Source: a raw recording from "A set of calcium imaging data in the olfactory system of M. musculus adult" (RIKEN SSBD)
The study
The authors use in vivo two-photon GCaMP imaging of sensory neurons, their axon terminals in glomeruli, and mitral/tufted (M/T) cells, to compare activity during nasal airflow (natural breathing, artificial sniffing or continuous flow) and during odors at several dilutions.

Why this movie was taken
It is one trial of a series pairing 'Hex' (hexanoic acid or hexanal, 1:100) with continuous or periodic airflow; this one is labelled continuous, in place of sniff pulses. The structures are M/T dendrites in glomeruli (inferred); the GCaMP variant is not recorded. Both panels show the same 509 x 24 µm strip, 0.66 µm per pixel. Top (gray): fluorescence, lightly smoothed. Bottom: dF/F against the mean of 47-52 s: black no change, red +30%, yellow +80%, white +150% or more, blue -25%, cyan -50%; 4 µm blur, detector offset not subtracted. 207 frames, 0.106 s apart, each the mean of 3 scans, cover 47.0-68.8 s of a 76 s recording. Stimulus times are not recorded; odor onset near 54 s is inferred from sampled trials of the series, and the odor may be pulsed. No motion or bleaching correction, so movement can mimic dF/F changes. Odor and airflow are inferred from file labels.

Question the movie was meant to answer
Does fluorescence along the strip change around odor delivery under continuous airflow, and if so where, when and in which direction?

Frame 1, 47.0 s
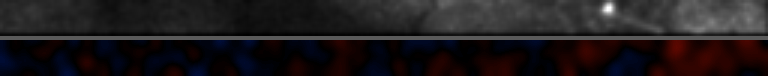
The strip crosses the glomerular layer of the mouse olfactory bulb, where sensory axons carrying the same receptor converge on the dendritic tufts of mitral and tufted (M/T) cells. Odor-driven sensory axons release glutamate there, the tufts depolarize, and calcium entry brightens GCaMP, while periglomerular and short-axon cells limit the response and can push neighbouring glomeruli below their resting level. Sniffing normally delivers odor in pulses, and airflow alone can drive some sensory neurons mechanically. Steady flow removes the sniff rhythm, so this trial asks what odor does to M/T calcium without it.

The M/T tufts are now at rest, before the inferred odor onset. Broad patches of brighter neuropil, probably separate glomeruli, lie among dimmer tissue, though resting brightness reflects indicator level and focus as well as calcium. A very bright body about 8 µm across, perhaps a small soma or a dendrite seen end-on, sits near a thin process running toward the brightest patch. Most of the strip shows only weak, mixed deviations, as expected from noise. That brightest patch is modestly and more uniformly above its own 47–52 s mean, which could be spontaneous or airflow-driven activity, slow bleaching, or slight movement; one frame cannot separate these.

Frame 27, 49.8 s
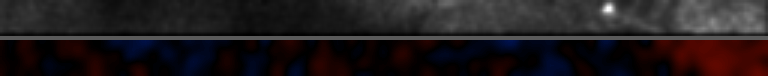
The M/T tufts of the brightest glomerulus are fluctuating spontaneously, well before the inferred odor onset. Their calcium dips about 10% at 48.1–48.3 s, then swings between peaks 10–20% above the 47–52 s mean at 48.5, 49.0 and 49.7 s and troughs 10–15% below it at 48.8 and 49.3 s. These are quick cycles about 0.6 s apart rather than one long pause. Each swing fills this patch to its border, while neighbouring neuropil shows only weak, mixed changes. The thin process leading to it changes by only a few percent, so nothing yet ties it to this glomerulus.

Such unison suggests tufts sharing a drive that waxes and wanes, perhaps from external tufted cells, which burst rhythmically in slices (PMC5776129), or from sensory axons, whose sensitivity to air pressure is thought to carry breathing-linked activity (PMC8007577). In other trials of this strip with sniff-like airflow, this glomerulus follows the pulses even without odor, which makes airflow-sensitive axons a good candidate; brief inhibition is another possibility. The bright body stays put and does not shift with the swings, arguing against sideways movement, though brief focus shifts remain possible. The repeated recovery makes bleaching an unlikely reason for the raised signal at 47.0 s.

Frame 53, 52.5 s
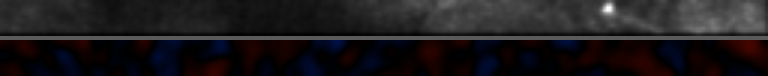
The M/T tufts of the brightest glomerulus keep fluctuating spontaneously, still before the inferred odor onset, but more weakly and less regularly. Their signal is about 10% above the baseline mean at 49.8 s and 10% below it at 50.3 s. It is slightly raised at 50.5 and 50.9 s, dips again to nearly 10% below at 51.1 s, and from 51.6 s stays mostly within about 5% of the mean.

Each excursion lasts only a few tenths of a second, as expected if brief shared bursts raise calcium and quiet gaps let it clear, with GCaMP smoothing both. The regular 0.6 s spacing seen earlier does not persist, so no steady rhythm drives this glomerulus now, which suits airflow without sniff pulses. The dips again stop near the glomerular border while other neuropil shows only weak, mixed changes, favouring local drive over global brain state or bleaching.

The thin process is only slightly brighter at 52.1–52.5 s, when the tufts sit near their mean. That is too small a change to tell whether it belongs to this glomerulus.

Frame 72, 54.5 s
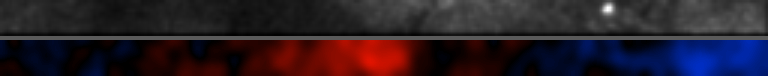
M/T tufts in the dim neuropil mid-strip have switched on, the first change that looks like an odor response. They sit at baseline through 54.4 s, then by 54.5 s rise together over roughly 100 µm, reaching nearly 30%. This onset, within about 0.1 s and close to the inferred odor time, suggests synchronous glutamate release from odor-activated sensory axons. The rise is strongest against a sharp border, beyond which the adjacent glomerulus barely changes, as expected if the two carry different receptors. Its weaker flank could be a second glomerulus or out-of-focus signal.

The brightest glomerulus is about 15% below its mean, but it was already 10% down at 54.3 s, before the mid-strip tufts moved, and it dipped similarly at 52.7 s and 53.6–53.9 s with recoveries between. A spontaneous pause therefore explains this moment at least as well as lateral inhibition through short-axon and periglomerular cells. The bright body has not moved, so sideways movement is an unlikely cause of the mid-strip rise.

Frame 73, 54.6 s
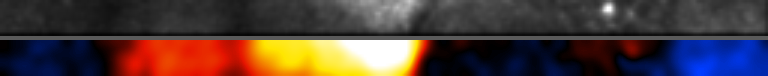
The M/T tufts in mid-strip now go from a weak rise to a very large calcium load. In about 0.1 s, dF/F near the sharp border climbs from roughly 30% to at least 150%, and the once-dim neuropil stands out in the raw fluorescence. So steep a rise suggests near-synchronous bursting, with sensory glutamate probably amplified by external tufted cells and glutamate spillover within the glomerulus.

Activity forms three levels: the strongest zone, a neighbour near 80–100%, and a broader flank near 40% that was mixed around baseline one frame ago. These plateaus support separate glomeruli with different odor sensitivity more than out-of-focus spread. The flank's apparent lag may only be a smaller response emerging from noise.

Beyond the border, tufts stay near baseline, so recruitment remains selective. The glomerulus brightest at rest stays about 20% down without clearly deepening, leaving inhibition and a spontaneous pause unresolved.

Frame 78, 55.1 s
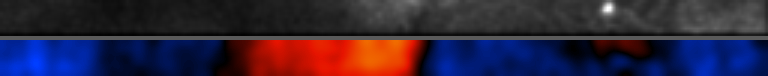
The M/T tufts' first odor burst is already ending, glomerulus by glomerulus. The weak flank falls from about 30–40% to baseline within 0.3 s, then to roughly 10% below it. The two stronger zones hold until 54.8 s before dropping together, to about 40% beside the border and 25% next to it by 55.1 s. These separate time courses further support distinct glomeruli. So quick a fall probably means firing collapsed, through periglomerular and granule cell feedback, reduced sensory release or the end of an odor pulse, with GCaMP decay slowing what we see.

Tufts beyond the border and at the far end past the flank also sink about 10–20% below baseline. Broad lateral inhibition could do this, but so could a fall in their own sensory input: in other work, suppressed M/T calcium nearly always came with reduced glutamate in the same glomerulus (PMC8059884). A focus shift could contribute. The glomerulus brightest at rest deepens to nearly 30% down at 54.9 s, then partly recovers. That timing favours odor-linked suppression slightly, but a spontaneous pause remains possible. Tissue beside the thin process brightens until 54.8 s and fades, so suppression is not universal.

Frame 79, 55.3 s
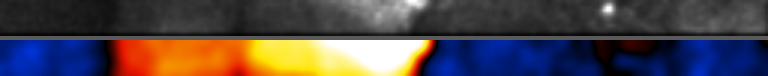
The M/T tufts fire a second near-synchronous burst, about 0.65 s after the first, so the preceding fall was a trough within the response. Within 0.1–0.2 s dF/F climbs from about 40–50% to at least 150% beside the sharp border, and from 25% to roughly 80–100% next to it. The weak flank jumps from slightly below baseline to about 50%, in step with its neighbours, so its earlier apparent lag probably reflected a small signal emerging from noise. It is about 90 µm wide, with a sharp outer edge and a slightly weaker seam on its inner side, which fits a separate glomerulus. A compact body right at the sharp border, inconspicuous in the first burst, now stands out, perhaps a tufted-cell soma or thick dendrite joining in.

Shared timing across glomeruli points to common drive, perhaps pulsed odor or residual breathing-related airflow, though coupled bursting with feedback inhibition could also do this. Two bursts cannot establish a rhythm.

Tufts beyond both borders stay about 10–20% below baseline without clearly deepening, as does the glomerulus brightest at rest. If this is lateral inhibition, it outlasts individual bursts.

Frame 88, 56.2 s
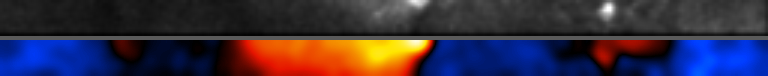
The M/T tufts repeat the whole burst cycle, peaking a third time by 55.9 s, about 0.6 s after the second. Two near-equal intervals suggest a rhythm of roughly 1.6 Hz despite the continuous-flow label. Pulsed odor or breathing-related airflow could entrain the sensory axons, and circuit bursting remains possible. Peak dF/F is reproduced in each zone, so little adaptation is visible, although the strongest zone exceeds the display range.

The flank falls from about 50% to baseline within 0.3 s after each peak, whereas the stronger glomeruli stay raised and still hold about 45% and 25% at 55.7 s. Larger calcium loads or longer firing could explain this persistence.

The glomerulus brightest at rest deepens just after both peaks, to about 20% down at 55.5 s and nearly 30% at 56.1 s, much as it did after the first burst. This strengthens the case for burst-linked suppression over a spontaneous pause. Tissue near the thin process brightens at the same moments. Surrounding texture does not visibly slide sideways, but a rhythmic focus change could contribute.

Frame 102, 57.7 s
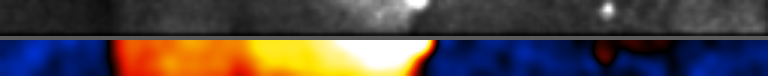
The M/T tufts keep bursting about 3 s into the response, through three more cycles, peaking near 56.5, 57.1 and 57.7 s. Spacing stays close to 0.6 s, with onsets regular to within a few hundredths of a second. Such clockwork matches the 0.6 s artificial-sniff interval used elsewhere in this series, so pulsed odor delivery is now the likeliest pacemaker; free breathing or circuit bursting should wander more. The strongest glomerulus again reaches at least 150%, and the flank about 45–55%, so neither sensory drive nor M/T responsiveness visibly fades. The flank sinks slightly below baseline at 56.9 and 57.5 s, so neuropil calcium is largely cleared each cycle. The compact body at the border does not clear: its troughs climb from roughly 70% to above 130%, so calcium accumulates there.

The non-responding glomeruli stay suppressed and are modulated by each burst. The one brightest at rest is deepest just after the peaks, at 56.1, 56.6 and 57.3 s, and tufts past the flank follow about 0.1 s later. Burst-linked inhibition with different delays fits, as does a phasic loss of sensory input. Tissue near the thin process brightens while the brightest glomerulus dips, so rhythmic focus shifts may add.

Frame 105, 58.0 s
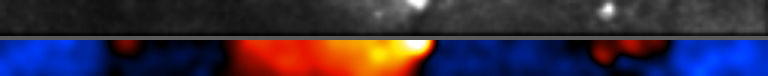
The M/T tufts are clearing calcium after the 57.7 s peak, and the glomeruli let go in sequence. The weak flank falls first, from about 50% to 30%, 12% and then just below baseline by 58.0 s. Its neighbour barely drops in the first 0.1 s, then sinks to about 30%. The strongest glomerulus holds until 57.8 s and falls to about 60%, although display saturation could hide an earlier start. Firing therefore probably stops sooner in the flank, whether because its sensory volley is shorter or its feedback inhibition earlier, so its quick return is more than just a smaller calcium load. The compact body at the sharp border stays above 150%, as expected if it is a tufted-cell soma or thick dendrite that clears calcium more slowly.

As the burst decays, the glomerulus brightest at rest and the tufts past the flank deepen together, to about 20–25% down. Delayed inhibition would fit, as would a brief loss of their own sensory input. Tissue near the thin process brightens meanwhile, so a focus shift remains possible.

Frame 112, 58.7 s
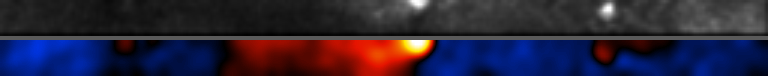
The M/T tufts fire a seventh burst, about 0.6 s after the last, and all three responding glomeruli peak together at 58.3 s. The previous decay bottoms out at 58.1 s. By 58.2 s the weak flank has gone from about 10% below baseline to 25%, half its full rise, while the two stronger glomeruli have covered about a quarter to a third of theirs. At 58.3 s they reach about 50%, 80% and at least 150%. The flank then drops to 25% by 58.4 s, when its neighbour still holds nearly 75%, and is below baseline by 58.6 s. Its volley therefore seems to start at nearly the same time but end sooner. Longer firing, with GCaMP integrating calcium, could prolong the stronger responses.

By 58.7 s the stronger glomeruli return to about 30% and 10%, matching or slightly below 58.1 s, so calcium is not accumulating in the neuropil.

The glomerulus brightest at rest deepens to about 25% down at 58.5 s, just after the peak, then recovers to about 10% by 58.7 s. Delayed inhibition or a pause in its sensory drive fits, but tissue beside the thin process brightens and fades simultaneously, leaving a focus shift possible.

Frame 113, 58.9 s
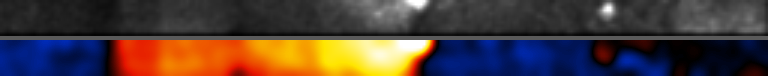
The M/T tufts start an eighth burst, about 0.6 s after the last, with all three responding glomeruli recruited within 0.1–0.2 s. The weak flank jumps from about 10% below baseline to 40–50%, already at its usual peak. Its neighbour climbs from about 10% to 60–70%, and the strongest zone from about 30% to around 110%, still short of its usual 150%. The flank being nearer its ceiling need not mean much earlier recruitment: a briefer volley tops out sooner, while stronger glomeruli that fire longer keep adding calcium. The dimmer seam inside the flank's inner border reappears, supporting two glomeruli.

The glomerulus brightest at rest recovers from about 10% down to near baseline just as this burst rises, so its suppression relaxes between bursts, as delayed feedback or a rhythmic dip in its own sensory drive would produce. Tissue beside the thin process barely changes meanwhile, so a focus shift explains this recovery less well. Tufts just beyond the sharp border remain suppressed.

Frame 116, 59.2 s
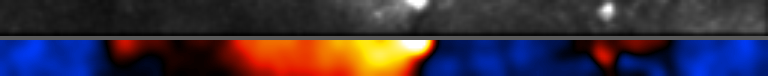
The M/T tufts complete their eighth burst, and the glomeruli again let go in sequence. The two stronger glomeruli peak at 59.0 s, at roughly 80% and at least 150%, while the weak flank is already on a plateau near 45%. The flank then halves to about 20% at 59.1 s and is near baseline by 59.2 s, whereas its neighbour has lost about a quarter by 59.1 s and still holds about 35–40% at 59.2 s, with the strongest zone near 75%. The repeat supports a shorter volley in the flank, probably from a briefer sensory input or earlier feedback inhibition. A small patch at its outer edge stays raised, perhaps a separate dendrite.

The glomerulus brightest at rest falls from near baseline to about 10% down at the peak, then about 20% down by 59.1 s, as tufts past the flank also deepen. Suppression starting during the burst suits rapid lateral inhibition, though reduced sensory input timed to the same pulse would look alike. Tissue beside the thin process brightens simultaneously, so a focus shift is again harder to exclude.

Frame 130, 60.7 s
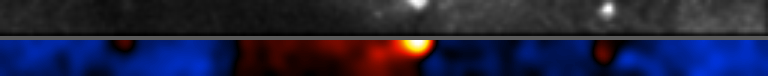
The M/T tufts fire a ninth and a tenth burst, peaking near 59.5–59.6 and 60.1 s, and then fall quiet. The tenth matches most earlier ones, with the flank near 50%, its neighbour near 80% and the strongest zone at least 150%, so six seconds of odor has caused little adaptation. In the ninth burst the flank peaks at 59.5 s and is already down by a third at 59.6 s, when the stronger glomeruli peak, consistent with its brief volley.

By 60.7 s, when the roughly 0.6 s rhythm should be starting another rise, the stronger glomeruli have instead sunk to about 15% and 5%, lower than in recent troughs, and the flank to about 15% below baseline. Sensory drive may be ending or just delayed.

The glomerulus brightest at rest is deepest just after each peak, about 25% down at 59.6–59.7 s and just over 20% at 60.2–60.3 s, with a partial recovery to 10% at 60.0 s between them. Similar dips after similar bursts fit burst-linked suppression, whether through inhibition or through a pause in its own sensory input.

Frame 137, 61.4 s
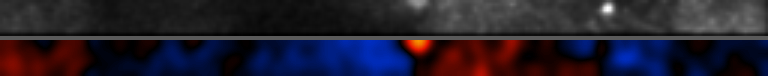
The M/T tufts have stopped bursting: no new peak appears through 61.4 s, about 1.3 s after the tenth burst and two cycles on. After ten evenly spaced bursts, this points to loss of odor drive rather than a mere delay, probably odor offset. The two stronger glomeruli reach baseline by 60.9 s, then sink about 10–15% below it, and the weak flank undershoots first and furthest, to about 17% below from 60.9 to 61.1 s, before returning near baseline by 61.4 s. Lingering feedback inhibition, M/T afterhyperpolarization or reduced sensory release could produce this. The compact body at their border fades steadily from at least 150% to about 45%, roughly three times more slowly than the neuropil, consistent with slow calcium clearance without renewed firing.

Suppressed tufts recover. Those beyond the sharp border pass from about 10% below to about 5% above baseline by 61.0 s and stay raised; tufts past the flank follow by 61.4 s, when the glomerulus brightest at rest is also near baseline. Release from odor-linked inhibition, with rebound, or returning sensory drive would explain this. The sustained reversal makes rhythmic movement alone less likely, though a lasting focus shift remains possible.

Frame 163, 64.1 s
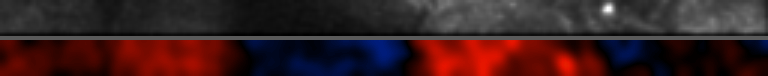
The M/T tufts settle into a sustained after-state that reverses the odor pattern, with no further burst through 64.1 s. Tufts beyond the sharp border, suppressed during odor, climb to about 15–20% above baseline by 62.3 s and 20–25% by 63.8 s, near 30% in places. Tufts at the far end past the flank, also suppressed during odor, rise 10–15%, and the weak flank about 15%. The strongest responder stays about 15% below, easing to 5–10% by 64.1 s, and its neighbour recovers from just under 10% below. Rebound after suppression, alongside lingering feedback inhibition or afterhyperpolarization where firing was strongest, would explain this, as would altered sensory drive. Fine processes beyond the border also look more distinct from 62.3 s, so a lasting focus shift may contribute, but the other trials of this strip show the same reversal, which makes chance drift less likely. The compact body at the border fades into its surroundings by 62.3 s, having cleared its calcium.

The glomerulus brightest at rest fluctuates quickly again, dipping about 13% at 62.3 and 62.8 s with a return to near baseline between, and peaking 5% above it at 63.7 s. Such dips without any burst resemble its pre-odor behaviour, so some of its dips during odor may also have been spontaneous. Nearby tissue stays raised throughout, so their opposition is not fixed.

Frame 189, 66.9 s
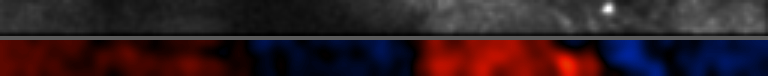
The M/T tufts are slowly relaxing from the odor after-state, while the glomerulus brightest at rest keeps pausing spontaneously. No odor-like burst appears. The weak flank eases from about 15% above baseline to roughly 7%, the far tufts fall from just over 10% to a little below it, and the strongest responder recovers from 5–10% below to about 5% below. These trends fit fading rebound and fading afterhyperpolarization or inhibition.

Tufts beyond the sharp border lag behind: they stay about 15–25% up, over 6 s after the last burst. That is long for simple rebound, so persistent drive or a lasting focus shift looks likelier there.

The brightest glomerulus drops about 15% at 64.6–64.9 s, recovers by 65.1 s, is 10–15% low at 65.5–66.2 s, peaks at 66.5 s and dips 10% again at 66.8 s. Such odor-free pauses resemble those before odor, so dips during odor need not all be odor-driven. The thin process partly recovers with this glomerulus at 66.5 s, which hints at a shared drive or focus but is too weak to decide.

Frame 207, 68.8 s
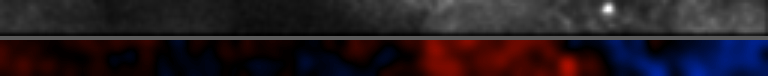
The M/T tufts are finishing their return from the odor after-state, with no new burst. The two strongest responders ease from a few percent below baseline to values around it from 67.8 s, apart from a slight dip beside the border at 68.5 s. The weak flank fades to near baseline, consistent with waning rebound and afterhyperpolarization or inhibition.

Tufts beyond the sharp border finally begin to relax, unevenly, from about 18% to 10–15% up. Fading drive or focus drifting back could explain this, so a permanent focus shift is not needed. The glomerulus brightest at rest keeps swinging: it rises to about 7% above baseline at 67.1 s, dips about 10% at 67.5, 68.0 and 68.4 s and at the end, and touches baseline at 67.7 and 68.6–68.7 s. Its recoveries argue against bleaching, and its dips look like the spontaneous pauses seen before odor.

Overall, odor recruited selected glomeruli in ten evenly spaced bursts despite the continuous-flow label, while others fell during odor. The regular 0.6 s spacing makes timed odor pulses the likeliest pacemaker, though no record of the valve or airflow confirms it.

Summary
In each olfactory bulb glomerulus, sensory axons carrying one receptor excite mitral/tufted (M/T) dendritic tufts, while local interneurons limit and spread inhibition. Here GCaMP reports tuft calcium. Before odor (47–54 s) most tufts were quiet, but the glomerulus brightest at rest fluctuated spontaneously, up and down by 10–20% within a few tenths of a second. From 54.5 s, tufts in dim mid-strip neuropil fired ten bursts 0.61 s apart, the last near 60.1 s. Calcium rose by at least 150% beside a sharp border, 80–100% in the adjoining zone and 40–60% in a flank, probably separate glomeruli. The flank's calcium usually fell first. Peaks declined only about 10% after the third burst. Tufts outside these zones sank 10–30%, through lateral inhibition, reduced sensory drive or both. Bursting had stopped by 60.9 s. The responders then fell 10–20% below baseline, the flank only briefly, while tufts beyond the border rose to about 20% (30% in places) by 62.7 s. Most of these changes had faded by 68.8 s, but tufts beyond the border were still 10–15% up.

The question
The movie answers partly. Fluorescence clearly changes near the inferred odor time: three adjoining mid-strip zones rise from 54.5 s (strong at 54.6 s), pulse until about 60.1 s and are near baseline by 60.9 s. The sharp border, reproducible peaks and fine texture that shifts by less than 0.5 µm make movement an unlikely cause of these rises. Decreases at both ends and beyond the border (54.6, 58.0, 60.7 s) and the later rise beyond the border (62.3–68.8 s) recur in a repeat continuous trial and two sniff-pulse trials of the same strip, so they are probably stimulus-linked, though a repeatable focus change is not excluded. Their cause is open: in other work M/T suppression mostly followed reduced glutamate input (PMC8059884). In the sniff-pulse trials the glomerulus brightest at rest and tufts beyond the border pulsed with airflow before odor; under continuous flow that rhythm is absent. Peaks also faded about 30% under sniff pulses against 10% here. With two trials of each kind, no stimulus times and no odor-free control, these differences and odor causation are not proven.

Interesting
1. M/T tufts burst at about 1.6 Hz despite the continuous-flow label. Onsets keep time to about 10 ms, and the other trials show the same ten bursts and interval, so timed odor pulses are the likeliest pacemaker; breathing or circuit bursting fits poorly. Recording valve timing, nasal pressure and respiration, and imaging sensory terminals, would settle it.

2. The flank's calcium stays high for a shorter time than in the stronger glomeruli (half-width about 0.25 against 0.30 s), starting only about 0.02 s earlier. Under sniff pulses all zones last about 0.25 s, so continuous flow may lengthen the strong responses rather than weak drive shortening the flank's. The order is secure, the cause is not, because GCaMP integration affects width. Vary concentration and flow with faster calcium or voltage imaging, with local GABA blockade.

3. A compact body at the border, inconspicuous at rest, accumulates calcium burst by burst (55.3–58.0 s), stays bright between bursts and fades by 62.3 s, about three times more slowly than the neuropil. It lights up at the same place in the other trials, so a tufted-cell soma or thick dendrite clearing calcium slowly is likelier than a structure drifting into focus. Fast volumetric imaging with a calcium-insensitive second fluorophore would identify it and also test the suppression and after-state.

